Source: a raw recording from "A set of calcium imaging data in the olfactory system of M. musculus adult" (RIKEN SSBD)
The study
The authors use in vivo two-photon calcium imaging at several stages of the adult mouse olfactory system, from sensory neurons to mitral/tufted cells, and compare activity during nasal airflow (natural breathing, artificial sniffing or continuous flow) and during odors at several dilutions.

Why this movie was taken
It is one of a series of short scans of the dorsal olfactory bulb in an anesthetized mouse, recording ongoing activity with no odor listed. GCaMP3 (brighter when calcium rises) reports mitral/tufted cell dendrites in glomeruli. Both panels show the same 509 x 56 µm strip, 0.66 µm per displayed pixel after 3x enlargement. Top: gray fluorescence, lightly smoothed. Bottom: dF/F against the mean of the whole movie, 5 µm Gaussian blur: black no change, red +12%, yellow +32%, white +60% or more, blue -10%, cyan -20%. There is no separate baseline period, so colors mean above or below the movie's own average. 120 frames, 0.061 s apart, 0.0 to 7.3 s. Sniff times and airflow condition are unknown; motion and bleaching are uncorrected; detector offset is not subtracted. Individual glomeruli are not labeled.

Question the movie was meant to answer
Does calcium in mitral/tufted dendrites change over time without a listed odor, and if so, where and with what timing?

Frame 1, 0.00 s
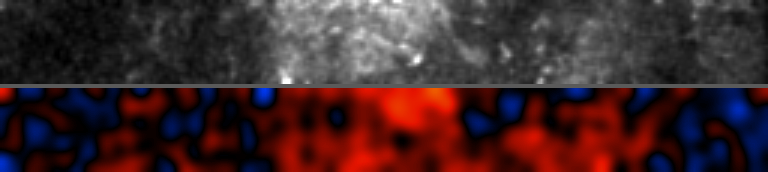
Mitral and tufted cells, the output neurons of the olfactory bulb, each send an apical dendrite into a glomerulus, where its tuft receives glutamate from sensory axons that share one odorant receptor. Periglomerular and short-axon cells shape that input, and the output neurons carry the result to the cortex. Spikes and synaptic drive let calcium into the tufts, and GCaMP3 reports this with a lag of tens to hundreds of milliseconds. In other work, breathing alone can pace these cells, partly because sensory neurons respond to airflow pressure as well as to odorants (PMC7378796), and tufts can also fire through intrinsic bursting. This scan asks whether such activity appears without a listed odor, and whether neighboring glomeruli share its timing.

The densest labeled neuropil, about 120 µm across near the middle of the strip, probably holds one or two glomeruli, with small bright dendritic profiles or somata in and around it. Calcium there is already above the movie's average, by about 6% overall and mostly by 2 to 12%, more on the side toward a dimmer neighboring patch, which is itself raised by about 4%. The flanks show only a weak mottle of both signs, as expected from noise over dim tissue. The central tufts may therefore have been caught during or after a burst, though uncorrected bleaching would also raise early frames; a later return to this level would favor activity.

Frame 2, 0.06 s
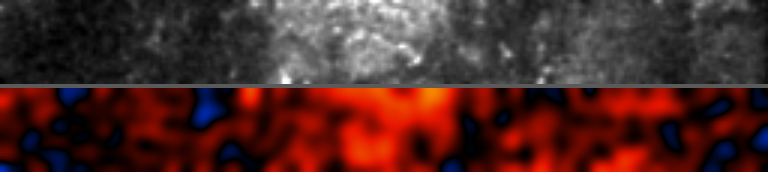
The central tufts hold their raised calcium and may still be gaining it. The higher patches, now around 15 to 22% above the movie's average, have spread from one edge of the dense neuropil into its middle. If the gain is real, these mitral and tufted dendrites are probably still receiving input or firing, since GCaMP3 sums calcium from successive spikes over longer than one 61 ms frame. Bleaching alone would lower the signal, so it does not explain an increase.

The dim flanks also shift toward positive values, while the neighboring patch gains signal in some spots and loses it in others, as frame noise would. A weak rise shared across the strip could mean common drive, such as airflow reaching many glomeruli, but out-of-focus neuropil or slight tissue movement could do the same. One frame step cannot separate these. The central glomerular region remains the only convincing site of elevated calcium.

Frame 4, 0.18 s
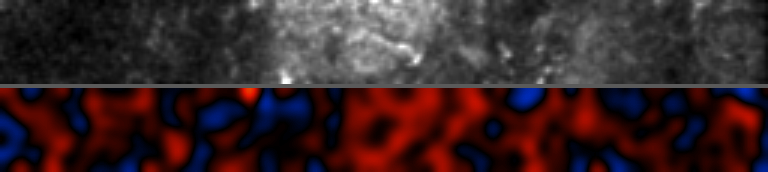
The central tufts are losing calcium, as expected if a burst or a bout of sensory drive has ended and pumps and exchangers are now clearing the ions. Averaged over the dense neuropil, their signal falls over two successive frames, from about 9% above the movie's average to 6% and then 3%. The side away from the neighboring patch, which started lower, reaches the average while the other side is still about 5% above it. Each side loses nearly the same amount, so they are probably clearing together from different starting levels.

The earlier idea of continuing drive therefore held at most until 0.06 s. A fall of this size in about 120 ms is within reach of GCaMP3, whose decay constant from high calcium has been given as about 150 ms (PMC4429559); the tufts' true resting level is also unknown, so the fraction cleared cannot be judged. The bright dendritic profiles stay in place, which argues against a large sideways movement. The patch falls too, from about 6% to under 2%, so shared drive or fast early bleaching could contribute, and only a later rise would exclude bleaching as the main cause. The flanks return to a mixed mottle.

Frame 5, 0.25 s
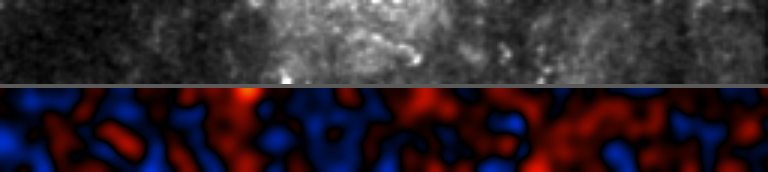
The central tufts finish clearing this bout of calcium, and the dense neuropil now averages about zero against the movie's mean. The side that started lower is about 1% below average and the opposite side about 1% above it, with a remnant near 10% along one edge. Both sides have fallen together since 0.06 s, which favors a common drive ending in one glomerulus, or in two driven alike. The dendritic profiles remain in place, so a sideways shift is unlikely to explain the fall, but a focus change or early bleaching still could.

The neighboring dimmer patch no longer falls with it: it holds at about 2% above average. If this persists, its mitral and tufted cells may be driven on a different schedule, but the difference is still close to frame noise. A small spot bordering the dense neuropil stays raised by about 10 to 15% over both frames, perhaps one dendrite or soma with its own activity, although slight movement at such a bright edge could mimic this.

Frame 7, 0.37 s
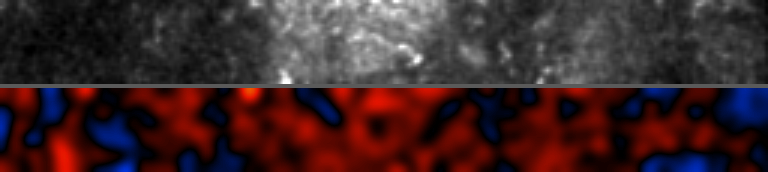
Calcium in the central tufts turns upward again, probably because the mitral and tufted cells are receiving new input or firing. At 0.31 s the dense neuropil was still at the movie's average. One frame later it averages about 4.5% above it, with both sides raised by similar amounts and the dendritic profiles in place. Bleaching cannot produce such a recovery, so it is unlikely to be the whole cause of the earlier fall. The shared rise also weakens the case for two independently driven glomeruli.

The neighboring patch hardly takes part. It stays about 2 to 3% above average through these frames, and its changes of roughly 1% are no larger than frame noise, so no lead or lag between the two regions can be read. Parts of the dim flank rise weakly with the central tufts, so common airflow drive, scattered light from the neuropil or a small focus change remains possible. The small bordering spot dips at 0.31 s but stays above average, which keeps separate activity there possible.

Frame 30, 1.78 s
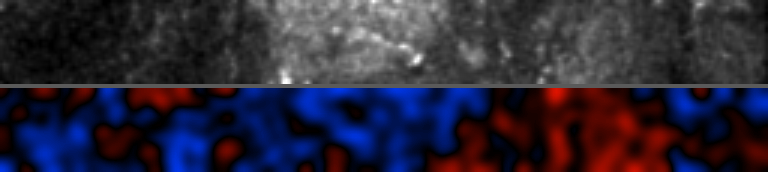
The two regions now behave differently, so their mitral and tufted cells are probably driven or inhibited partly independently. The central tufts pulse repeatedly: their calcium peaks at 0.43, 0.80, 1.17 and 1.53 s, about 0.37 s apart, swinging 7 to 8% from trough to peak, and is about 3% below the movie's average by 1.78 s. The neighboring patch instead makes one slow excursion. It sinks to 5% below average at 0.67 s, climbs to 4% above it between 0.80 and 0.92 s, mostly while the central tufts are falling, and stays raised through 1.78 s, with one spot near 17% at 1.41 s.

Bleaching cannot produce recoveries in either region, and a focus change shared by the strip would not readily produce opposite signs, though it could affect structures unequally. The common level at 0.37 s therefore does not mean the regions are locked together. Separate sensory input, local inhibition or intrinsic bursting could explain the split. A central rate of 2.7 per second lies within the 2 to 4 per second quoted for breathing in anesthetized rodents (PMC7378796), but without sniff times neither pattern can be tied to it. Each central fall takes about 0.2 s, which GCaMP3 can follow.

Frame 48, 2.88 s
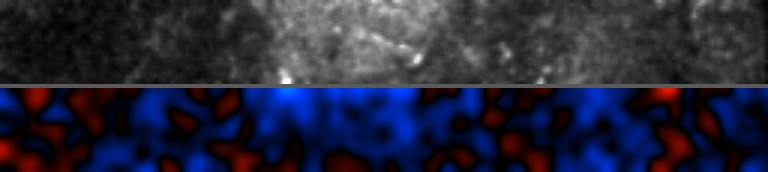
The central mitral and tufted tufts keep pulsing at an even pace, as repeated bouts of input or firing would produce. Their calcium peaks at 1.90, 2.27 and 2.64 s, about 3 to 4.5% above the movie's average, and falls to 3 to 4% below it between peaks, including 2.88 s. The spacing of 0.37 s matches the earlier pulses. Each rise takes about 0.12 s and each fall about 0.25 s, a quick-up, slow-down shape expected when GCaMP3 reports a short burst and then releases calcium. Near 2.7 per second, this fits breathing rates seen in other anesthetized rodents, but sniff times are missing.

The neighboring patch ends its slow episode: still 3 to 4% above average at 1.90 s, it passes the average near 2.1 s and reaches about 5% below at 2.45 s, without following the central pulses. Its drive has probably ebbed, supporting partly independent regulation. The flank beyond the patch also dims by about 5% near 2.3 s, so that change may be shared by more than one glomerulus. Dendritic profiles stay in place, yet breathing-linked focus shifts could still add to the small central pulses.

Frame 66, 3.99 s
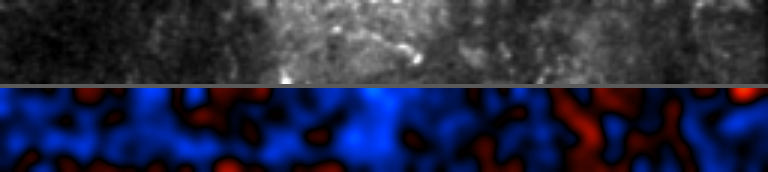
The central mitral and tufted tufts complete three more calcium pulses and return to a low state, which supports recurring bouts of synaptic drive or intrinsic bursting. Their calcium peaks at 3.01, 3.37 and 3.74 to 3.80 s, still about 0.37 s apart, but the pulses shrink: the swing goes from about 9% to 7% and then 6%, and the last peak stands only 1.5% above the movie's average. Each bout may be weaker, or may start from a different calcium level. By 3.99 s the tufts are about 4.5% below average.

The side away from the neighboring patch reads higher at the last peak, but also in the troughs before and after it, while its swing is no larger than the other side's. This looks like a slow difference in level, not stronger input to one side during the pulse. The patch stays below average almost throughout, about 4 to 5% below near 3.3 s and again at 3.74 s while the central tufts peak, then reaches the average at 3.99 s. Separate drive or local inhibition could explain this. A small focus movement remains possible, but the fall over about 0.25 s is not too quick for GCaMP3.

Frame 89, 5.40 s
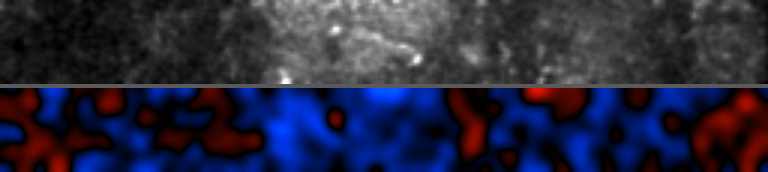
The neighboring patch goes through a strong slow episode while the central tufts keep their own pace, so the two groups of mitral and tufted cells are following different kinds of drive. Calcium in the patch climbs from near average at 3.99 s to 7% above it at 4.11 s, holds near 4%, surges again to about 9% at 4.54 s, with spots near 17%, and returns to average by 4.78 s. A small rise of about 3% follows at 5.15 s, and it is low again by 5.40 s. The flank beyond the patch also rises, to about 6% at 4.23 s and nearly 5% at 4.54 to 4.60 s. In bulb slices, mitral cells show slow depolarizations of glomerular origin about 0.3 times per second (PMC5776129), so the patch may be generating its episode locally.

The central tufts peak at 4.11, 4.48, 4.85 and 5.21 s, each only about 2% above the movie's average but rising from troughs as low as 6% below, so the swing of 7 to 8% shows their pacing has not weakened. The two patch crests fall within a frame of central peaks; shared input might time them, but two coincidences are weak evidence. One bright central profile stays slightly raised in both 5.03 to 5.09 s and 5.40 s troughs, following the rhythm less than the neuropil around it.

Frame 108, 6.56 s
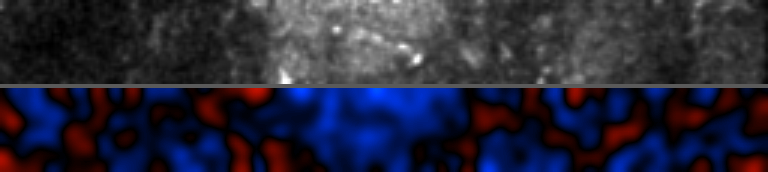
The central mitral and tufted tufts still pulse late in the scan, so their recurring drive or intrinsic bursting has not run down. Calcium peaks at 5.58, 5.95 and 6.32 s, about 0.37 s apart, and these peaks grow from about 2.5% to 4.5% above the movie's average. Around the last one it is about 5% below average at 6.20 s and about 3.5 to 4% below again by 6.50 to 6.56 s. That rise is larger on the side away from the neighboring patch, and the difference persists into the next trough, so it may be a slow shift in level as much as a stronger pulse.

About half of this fall occurs within one 61 ms frame, a little faster than expected for GCaMP3, so noise may sharpen it.

The patch is in its quietest state so far, reaching about 6% below average at 5.89 to 6.01 s and recovering to about 1% below by 6.56 s. It shows no pulses matching the central ones, which suggests that its input is weak now or that its cells are held down by inhibition. The central profile that stayed raised earlier is low at 6.20 s, which argues against persistently slow clearance there.

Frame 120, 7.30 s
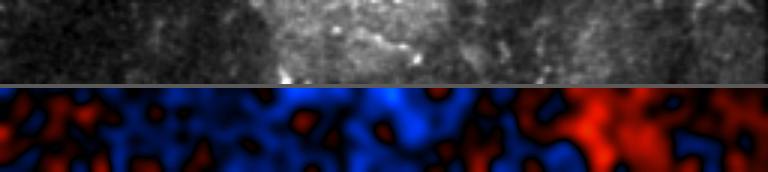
The neighboring patch begins another slow calcium episode just as the central tufts shut down, so its mitral and tufted cells probably receive input or burst on their own schedule. The central tufts peak at 6.69 s and again at 7.05 to 7.12 s, each nearly 4% above the movie's average, with about 5% below average between them at 6.93 s, and are about 3% below again at 7.30 s. The patch is 1 to 3% below average through most of this time, reaches the average at 7.12 s, then rises to 5% at 7.18 s and 7% at 7.24 s, with one spot above 20%, and remains raised as the scan ends. This is large but not larger than its surge at 4.54 s.

The patch shows no steady pulse at the central rate, so its rise after a central peak need not be a delayed response to it. Opposite signs and a multi-frame rise are hard to explain by one shared focus shift. The central tufts have now peaked 20 times, close to every 0.37 s, which points to a steady pacemaker such as breathing; sniff times would be needed to show it. The scan therefore supports ongoing, regionally distinct activity without a listed odor.

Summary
Sensory axons drive mitral and tufted cell tufts in each glomerulus, local interneurons shape that input, and GCaMP3 reports the resulting calcium. The central tufts pulse on every cycle of a steady rhythm: 20 highs from 0.06 to 7.12 s, about 0.37 s apart (2.7 per second). Averaged over the dense neuropil, each pulse swings 6 to 9%, with highs about 1.5 to 9% above the movie's average and lows down to 6.5% below. Rises usually take about 0.12 s and falls about 0.25 s. Both sides of the dense neuropil pulse in phase, as one glomerulus or two similarly driven ones would.

The neighboring patch has no detectable component at that rate. Its tufts show slow episodes at about 0.9 to 2.0 s and 4.0 to 4.75 s, with a small rise at 5.15 s, and a third starts at 7.15 s. The strongest moment is about 9% at 4.54 s. They are low near 0.7 s, mostly low at 2.1 to 3.9 s and 5.3 to 7.1 s. The flank beyond the patch shares part of the 4 s episode, and the flank on the far side of the central tufts carries a weak copy of the central rhythm, near 1%, which could be its own activity or out-of-focus light.

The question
The movie largely answers this. Calcium signals change without a listed odor, in at least two regions with different timing: the central tufts pulse about 2.7 times per second, and the patch changes over seconds. Central tufts are low while the patch is high at 1.78 and 7.30 s, and both are low at 5.40 s. Both patterns recover repeatedly, so bleaching cannot explain them, although a slow overall decline of about 5% in these regions may include it. Movement is an unlikely main cause of the central pulses: they fill the neuropil, are weak in several of the bright thin profiles that a focus change should affect most, and are absent from the patch. Sideways shifts are about 0.1 µm, far too small. The falls are within reach of GCaMP3, for which a decay constant of about 150 ms has been quoted (PMC4429559). The rate fits breathing in anesthetized rodents, 2 to 4 per second (PMC7378796), and two other scans of this series contain glomerular regions pulsing at about 2.9 per second. Without sniff times or airflow condition, the movie cannot show that breathing drives the rhythm.

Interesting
1. The patch's slow episodes begin about 3 s apart (0.9, 4.0 and 7.15 s). In bulb slices, mitral cells show spontaneous long-lasting depolarizations of glomerular origin at about 0.3 per second (PMC5776129), so the patch may generate its episodes locally; feedback, neuromodulation or slow sensory input could also do so. I am confident of the episodes, but weakly sure of a rhythm from three onsets. Longer scans with breathing recordings, nostril occlusion and local block of glutamate receptors would test it.

2. One region follows the fast rhythm and its neighbor does not. In other work most sensory glomeruli lock to breathing under anesthesia (PMC7378796), so the patch's tufts may receive weak airflow-driven input, be held down by inhibition, or belong mainly to mitral cells, whose calcium locks less often than that of tufted cells. Confidence in the difference is high, in its cause low. Imaging sensory axons and output tufts in the same glomeruli would separate these.

3. The tissue seems to sway sideways by about 0.1 µm peak to peak at the central rate, with a similar phase along the strip. Breathing would do this, so the sway hints that breathing and the calcium rhythm share a clock. Confidence is low because the sway is close to measurement noise. Recording chest movement and nasal airflow together with the scan would settle it.

